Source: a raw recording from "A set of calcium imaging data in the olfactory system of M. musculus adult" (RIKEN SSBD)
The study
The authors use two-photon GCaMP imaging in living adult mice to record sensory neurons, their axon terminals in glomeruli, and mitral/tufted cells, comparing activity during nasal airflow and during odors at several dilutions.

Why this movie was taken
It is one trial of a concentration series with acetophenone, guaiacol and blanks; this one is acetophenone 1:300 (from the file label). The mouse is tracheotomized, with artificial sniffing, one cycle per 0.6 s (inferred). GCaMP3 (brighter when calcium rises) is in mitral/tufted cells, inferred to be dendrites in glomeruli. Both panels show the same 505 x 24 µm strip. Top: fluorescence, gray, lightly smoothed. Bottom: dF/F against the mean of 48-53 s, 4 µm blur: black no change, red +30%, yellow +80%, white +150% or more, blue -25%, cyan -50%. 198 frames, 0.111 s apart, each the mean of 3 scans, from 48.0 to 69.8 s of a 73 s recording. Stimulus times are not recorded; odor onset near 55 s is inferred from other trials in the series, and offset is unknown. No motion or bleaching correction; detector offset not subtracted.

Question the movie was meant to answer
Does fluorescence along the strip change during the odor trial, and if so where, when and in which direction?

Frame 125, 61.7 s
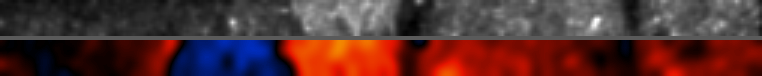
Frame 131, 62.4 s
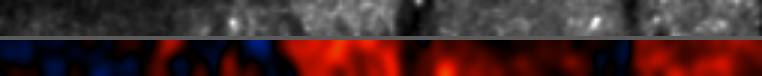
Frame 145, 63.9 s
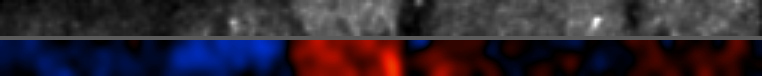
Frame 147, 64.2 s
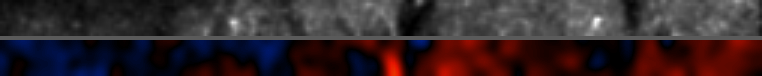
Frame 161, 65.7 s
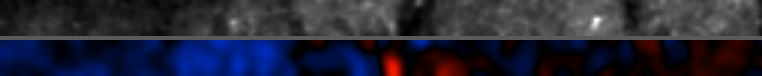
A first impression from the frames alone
The excited tuft's sniff pulse moves further from its resting phase as odor drive fades, until it looks inverted. Frames and notes: before odor the two tufts pulse almost together. During strong drive the excited tuft peaks only about 0.1 s early. From about 61.5 s its pulses shrink, yet the noted peaks (62.2, 62.7, 63.3, 64.0, 64.5, 65.2, 65.7 s) fall about 0.2-0.3 s before the resting phase, close to antiphase with the neighbour. At 65.7 s the neighbour is at its trough while this tuft is near baseline; at 66.0 s the neighbour has risen and this tuft has dropped. If strong input alone advanced firing, waning drive should bring the phase back. Inference: each airflow volley may now produce a net dip here, so the sniff response has changed sign through inhibition recruited by its neighbours or through loss of its own airflow input. Alternatively only an early odor-driven component survives, with the later airflow component missing.

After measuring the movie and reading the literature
Sniff pulses flip timing after an odor ends
In one spot of a mouse's olfactory bulb, in one trial, the small brightness pulse that follows each puff of air moved within about 1.5 seconds of a strong odor ending to nearly the opposite moment of its neighbour's pulse, and stayed there while it shrank; the cause was not tested.

First, what is missing. No test of cause was possible: no receptor block, receptor-terminal recording, sniff commands or raw scans. The full effect is one tuft in one trial.

At rest, in this mouse with artificial sniffing, two neighbouring tufts of mitral/tufted dendrites brighten together once per 0.6 s airflow cycle; the later-excited one leads by about 45 ms. During strong acetophenone it brightens to more than twice its baseline and leads by about 110-140 ms, while the neighbour falls silent. Phase advance during odor is published for mitral cells.

The odd part follows odor offset, near 61.3 s. The neighbour resumes at its old time. The excited tuft's pulse rotates from -147 ms at 60.5 s to -273 ms at 62.0 s and then holds. Cycle by cycle it is more than 200 ms from its neighbour in 8 of 8 cycles from 61.8 to 66.6 s, against 0 of 11 before odor and 0 of 24 in the blank. The reader's peak list is right; the title should say that the phase rotates quickly and locks.

Signal processing does not explain it: every pixel of the tuft shifts, three-scan averaging leaves phase unchanged, and a falling baseline does not shift normal pulses. Focus change cannot be tested.

It is not general. Among 10 excited tuft-trials in four odor movies, 1 shows stable antiphase, 3 (counting that one) show a clear early shift beyond 100 ms plus one within noise, 4 are unshifted and 2 are delayed. The early shifts belong to the strongest responses, noticed after the fact.

A fixed-component description separates two cases. In the main movie the resting component must take a negative weight in 5 of 5 windows; at 1:2700 its weight is near zero. So the airflow response is lost at both dilutions and looks reversed only at the higher one. I favour inhibition during clean-air volleys (40%), because the trough falls near the neighbours' peaks. Against it, amplitude no longer tracks mean brightness once time is removed (r = 0.24), and most excited tufts with active neighbours do not reverse. Leftover odorant peaking between puffs (25%) and a surviving early component that moved (20%) remain open.

Clean-air suppression of some tufted cells is published (PMC6597857). Left as new is the same tuft switching after an odor. The presumed source paper could not be read and may already plot this.

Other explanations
1. Leftover odorant or receptor after-response peaking at another time in the cycle (clean inflow dilutes odor; it recovers between puffs). For: decaying pulse, larger after the higher concentration, no inhibition needed. Against: nothing decisive; two other tufts excited in the same trial keep their phase (left +3, right +/-13 ms). About 25%. Untested: needs receptor-terminal imaging.

2. Only the early odor component survives, airflow component missing (the reader's alternative). This fits 1:2700 well: resting weight near 0, odor weight 0.14-0.23. In the main movie it fails with a fixed odor component, which sits at -167 ms against -258 to -278 observed, and survives only if that component moved a further ~100 ms. About 20%.

3. Early- and late-phase cells mixed in the tuft, only one class still active. No direct evidence; every pixel shifts together, but fine mixing would hide this. About 10%.

4. Artefact (motion, slope, averaging, leakage from S, offset). Checks negative in the window that matters; positive leakage from S cannot give antiphase; focus change not testable. Under 5%.

5. Change of sniff clock. Excluded: S and the right tufts keep the pre-odor clock.

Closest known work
PMC6597857 (Short & Wachowiak 2019; passages read): nearest. Same: artificial inhalation, GCaMP, mouse mitral/tufted cells; clean-air-linked suppression in 21 of 231 superficial tufted cells and 2 of 89 mitral cells; odor-linked suppression of mitral cells visible only with enough ongoing activity. Differs: separate cells at 0.25 Hz. What is left as new: the same tuft moving from in-phase before odor to near antiphase after it, in one trial.

PMC7378796 (passages read): sniff-locking, odor-evoked phase advance in putative mitral cells, early hyperpolarization in putative tufted cells. Same: advance during odor. Differs: nothing on the post-odor period in the passages read.

PMC3432043 (passages read): respiration-locked membrane oscillations in rat mitral/tufted cells change type or are unmasked with excitability. Differs: current injection in rats, no odor offset.

PMC6397952 (passages read): responses to concentration decrements; spike count per sniff, not phase.

PMC4672005 (passages read): latency and amplitude change with concentration and adaptation, during odor.

PMC5179112 (search excerpt only; not opened): respiration-locked excitation followed by inhibition without odor. A lead, not a test.

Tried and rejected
Falling-baseline bias (simulated, negative). Three-scan averaging (simulated, no phase shift). Non-negative sums of fixed rest and odor components (tested mixes did not reach the phase; free weights go negative in the main movie). Amplitude tied to mean brightness (r 0.96 falls to 0.24 after time detrending), so dropped as support. Motion: first attempt failed on a library argument; column-profile version negative for 62-66 s. Off-frequency noise (0.030 at most against 0.112). Sub-halves of the tuft (both shift). The bright right-edge strand stays bright to about 65.7 s then steps down; its phase follows the tuft. Rise/fall asymmetry (uninformative). Raw scans, 1:300 repeats and receptor-terminal data unavailable.

